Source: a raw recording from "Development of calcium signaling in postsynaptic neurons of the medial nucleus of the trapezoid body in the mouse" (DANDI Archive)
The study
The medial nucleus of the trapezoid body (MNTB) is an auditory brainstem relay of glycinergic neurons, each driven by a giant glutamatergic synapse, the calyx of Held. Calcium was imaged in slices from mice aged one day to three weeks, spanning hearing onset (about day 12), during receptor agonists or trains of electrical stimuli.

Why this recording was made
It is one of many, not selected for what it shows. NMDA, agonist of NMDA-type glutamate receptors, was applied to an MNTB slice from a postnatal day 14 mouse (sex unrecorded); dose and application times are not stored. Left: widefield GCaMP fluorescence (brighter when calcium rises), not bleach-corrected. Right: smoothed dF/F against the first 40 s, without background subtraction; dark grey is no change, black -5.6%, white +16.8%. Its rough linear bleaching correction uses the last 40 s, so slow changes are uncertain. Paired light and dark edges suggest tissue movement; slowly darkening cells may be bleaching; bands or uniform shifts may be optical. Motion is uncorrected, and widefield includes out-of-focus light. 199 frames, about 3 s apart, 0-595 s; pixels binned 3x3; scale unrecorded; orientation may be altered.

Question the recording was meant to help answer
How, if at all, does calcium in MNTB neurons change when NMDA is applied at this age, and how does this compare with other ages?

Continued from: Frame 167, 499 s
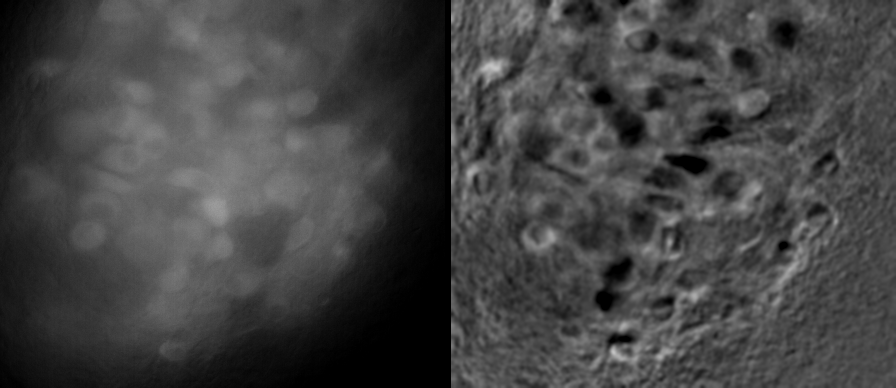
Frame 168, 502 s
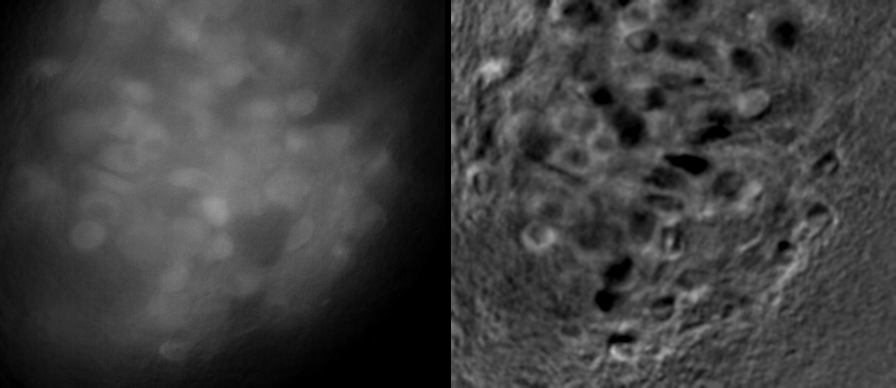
The MNTB neurons remain quiet: within these 3 s no soma starts a calcium rise and no earlier responder re-enters. The ring-like pair, the crescent-shaped rims and the dark somata keep the same outlines and internal contrast. The only difference is a slight dimming shared by somata and the tissue between them, about the size of earlier frame-to-frame dips. Calcium extrusion would be expected to follow each cell's own load and clearance rate, so a small illumination or optical fluctuation is more likely.

At the steep onsets seen around 156-183 s, single neurons brightened by several percent within a frame or two, so a comparable response in a focused soma should have been detectable here. The stillness shows that strong, fast calcium entry is absent, but not that calcium has returned exactly to rest, since bleaching and changed cell outlines obscure small lasting offsets.

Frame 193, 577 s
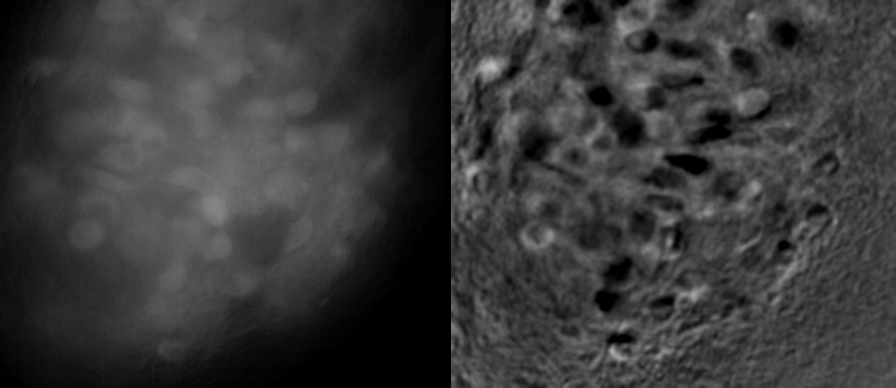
The MNTB neurons stay quiet for another 75 s: no soma starts a calcium rise, and none of the earlier responders re-enters. The ring-like pair, the lopsided rims and the dark elongated cell keep almost the same form, as expected if lasting changes in outline or focus, rather than ongoing calcium clearance, now set the pattern. Outward spreading of the tissue continues but has slowed further, to about 0.3% over the interval.

Small exceptions are slow and downward. A faint patch in the less crowded tissue beyond the main cluster gradually darkens, and the dark edge under a round bright soma thickens slightly. Defocus or the continuing tissue movement probably explains both, though indicator bleaching or loss could contribute to the patch.

Somata and neuropil together dim by about 1% until roughly 559 s, including a small abrupt dip then, and recover by 577 s. Because the change is uniform, it is optical or left by the bleaching correction rather than calcium. That correction draws on these closing frames, so a flat background cannot establish that calcium has fully returned to rest. Without a known NMDA application period, this silence also cannot distinguish washout from desensitization.

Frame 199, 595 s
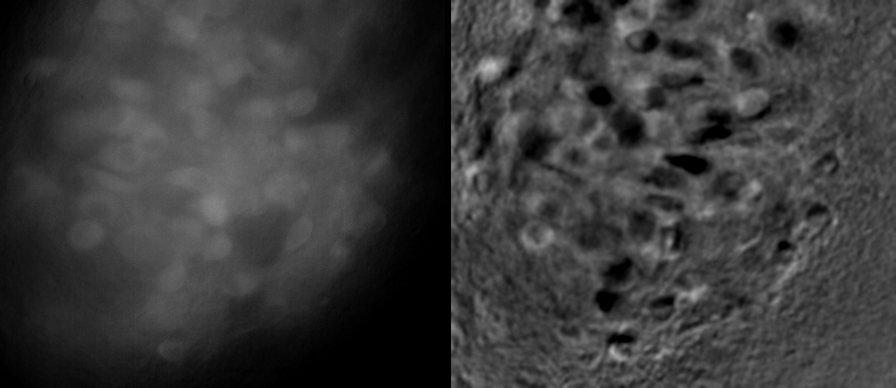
The MNTB neurons end the recording quiet: no soma starts a calcium rise and no earlier responder re-enters. The rims, the ring-like pair and the dark somata keep their form, and the patch that was darkening beyond the main cluster does not clearly deepen further. Brief dimming near 583 and 589-592 s is confined mainly to bands at two edges of the field and is gone by 595 s, so it is optical.

Across the movie, the convincing calcium response is one tissue-wide episode. It entered from one side at about 153 s, crossed the field by 180 s, peaked near 201 s at about 13% above the pre-rise level, fell by half by about 330 s and flattened after 345 s. Individual somata rode on it with leads of a few percent and different onsets. If NMDA caused it, P14 tissue retains a substantial calcium response, whether by direct receptor entry or through voltage-gated channels. Outward spreading of the tissue by about 3% outlasted the calcium rise and may reflect swelling or slice movement. Out-of-focus light dilutes dF/F and blends cells, so somata that merge with their surroundings are not proven silent; comparing receptor strength needs the other ages and known drug timing.

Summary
MNTB principal neurons are inhibitory relays driven by calyx of Held glutamate. NMDA receptors can load them with calcium directly once depolarization relieves magnesium block, or indirectly by recruiting voltage-gated channels; buffers, pumps and mitochondria oppose the rise. For about 150 s the neurons stayed near rest, with slow drift and slight movement. From about 153 s a calcium rise entered from one side of the field, swept across it by 180 s and peaked near 201 s, about 13% above the pre-rise level in the central tissue. Individual somata rode on this front with leads of a few percent: a small soma and its rounder neighbour first, then scattered cells, then the large central soma at 180-186 s, which plateaued while others still loaded. Clearance then slowly won: about 86% of the rise remained at 228 s and half by about 330 s, and it flattened after a quick step at 336-345 s. The tissue meanwhile spread outward by about 3%, so rings, crescents and dark bodies increasingly showed changed outlines, focus or bleaching. No second calcium response appeared by 595 s.

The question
The movie answers yes for this slice: calcium rises at P14, in one tissue-wide episode with staggered single-cell onsets (156-162, 174, 180-186, 201 s), declining over minutes. A travelling onset rules out a simple illumination change. Other NMDA recordings in the dataset begin a similar rise at about 155-185 s (P7, P8 and two more at P14; one of these P14 files was named AMPA when acquired), which makes NMDA the probable cause and supports a shared application time. Rises in the central field were roughly 20% and 16% at P7 and P8, 15% here, 8-12% in the other P14 slices, and none visible in one P21 slice with few labelled cells and larger drift. That suggests decline with age, but one slice per condition, unequal expression and out-of-focus light prevent a firm comparison. Other work reports mainly GluN2A/2C-containing receptors in MNTB neurons after hearing onset [PMC5541344]. No blocker was applied, so direct receptor entry and voltage-gated entry cannot be separated, and somata that merge with their surroundings are not proven silent.

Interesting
First, the response travelled across the field over roughly 25 s, half-rise times running from about 160-165 s to 186 s. Drug spreading through the slice is the simplest cause; activity passing between cells could contribute. I am confident of the order, not its cause. A dye tracking drug arrival, repeated with tetrodotoxin, would separate them.

Second, neighbouring neurons differed in shape of response: the edge soma fell from 192 s and the central soma plateaued while the soma that filled last peaked only near 210 s. Unequal receptor content, excitability or clearance could explain this. Sectioned imaging with NMDA-receptor and calcium-channel blockers would test it.

Third, the tissue began spreading as calcium rose and continued long after it fell (228, 379, 595 s). NMDA makes cultured cortical neurons swell [PMC3758302], and ion and water entry may do so here. Confidence is low: the spread continued to the end, two other responding P14 slices did not clearly expand, and a slice relaxing or drifting through focus looks similar. Volumetric imaging with a calcium-insensitive dye and vehicle controls would help.

Fourth, initially brighter cells tended to dim most, notably the elongated cell, which darkened before the episode. They may be losing indicator, but bleaching less masked by background, or defocus, is at least as likely. A viability dye and an unstimulated bleaching control would distinguish these.

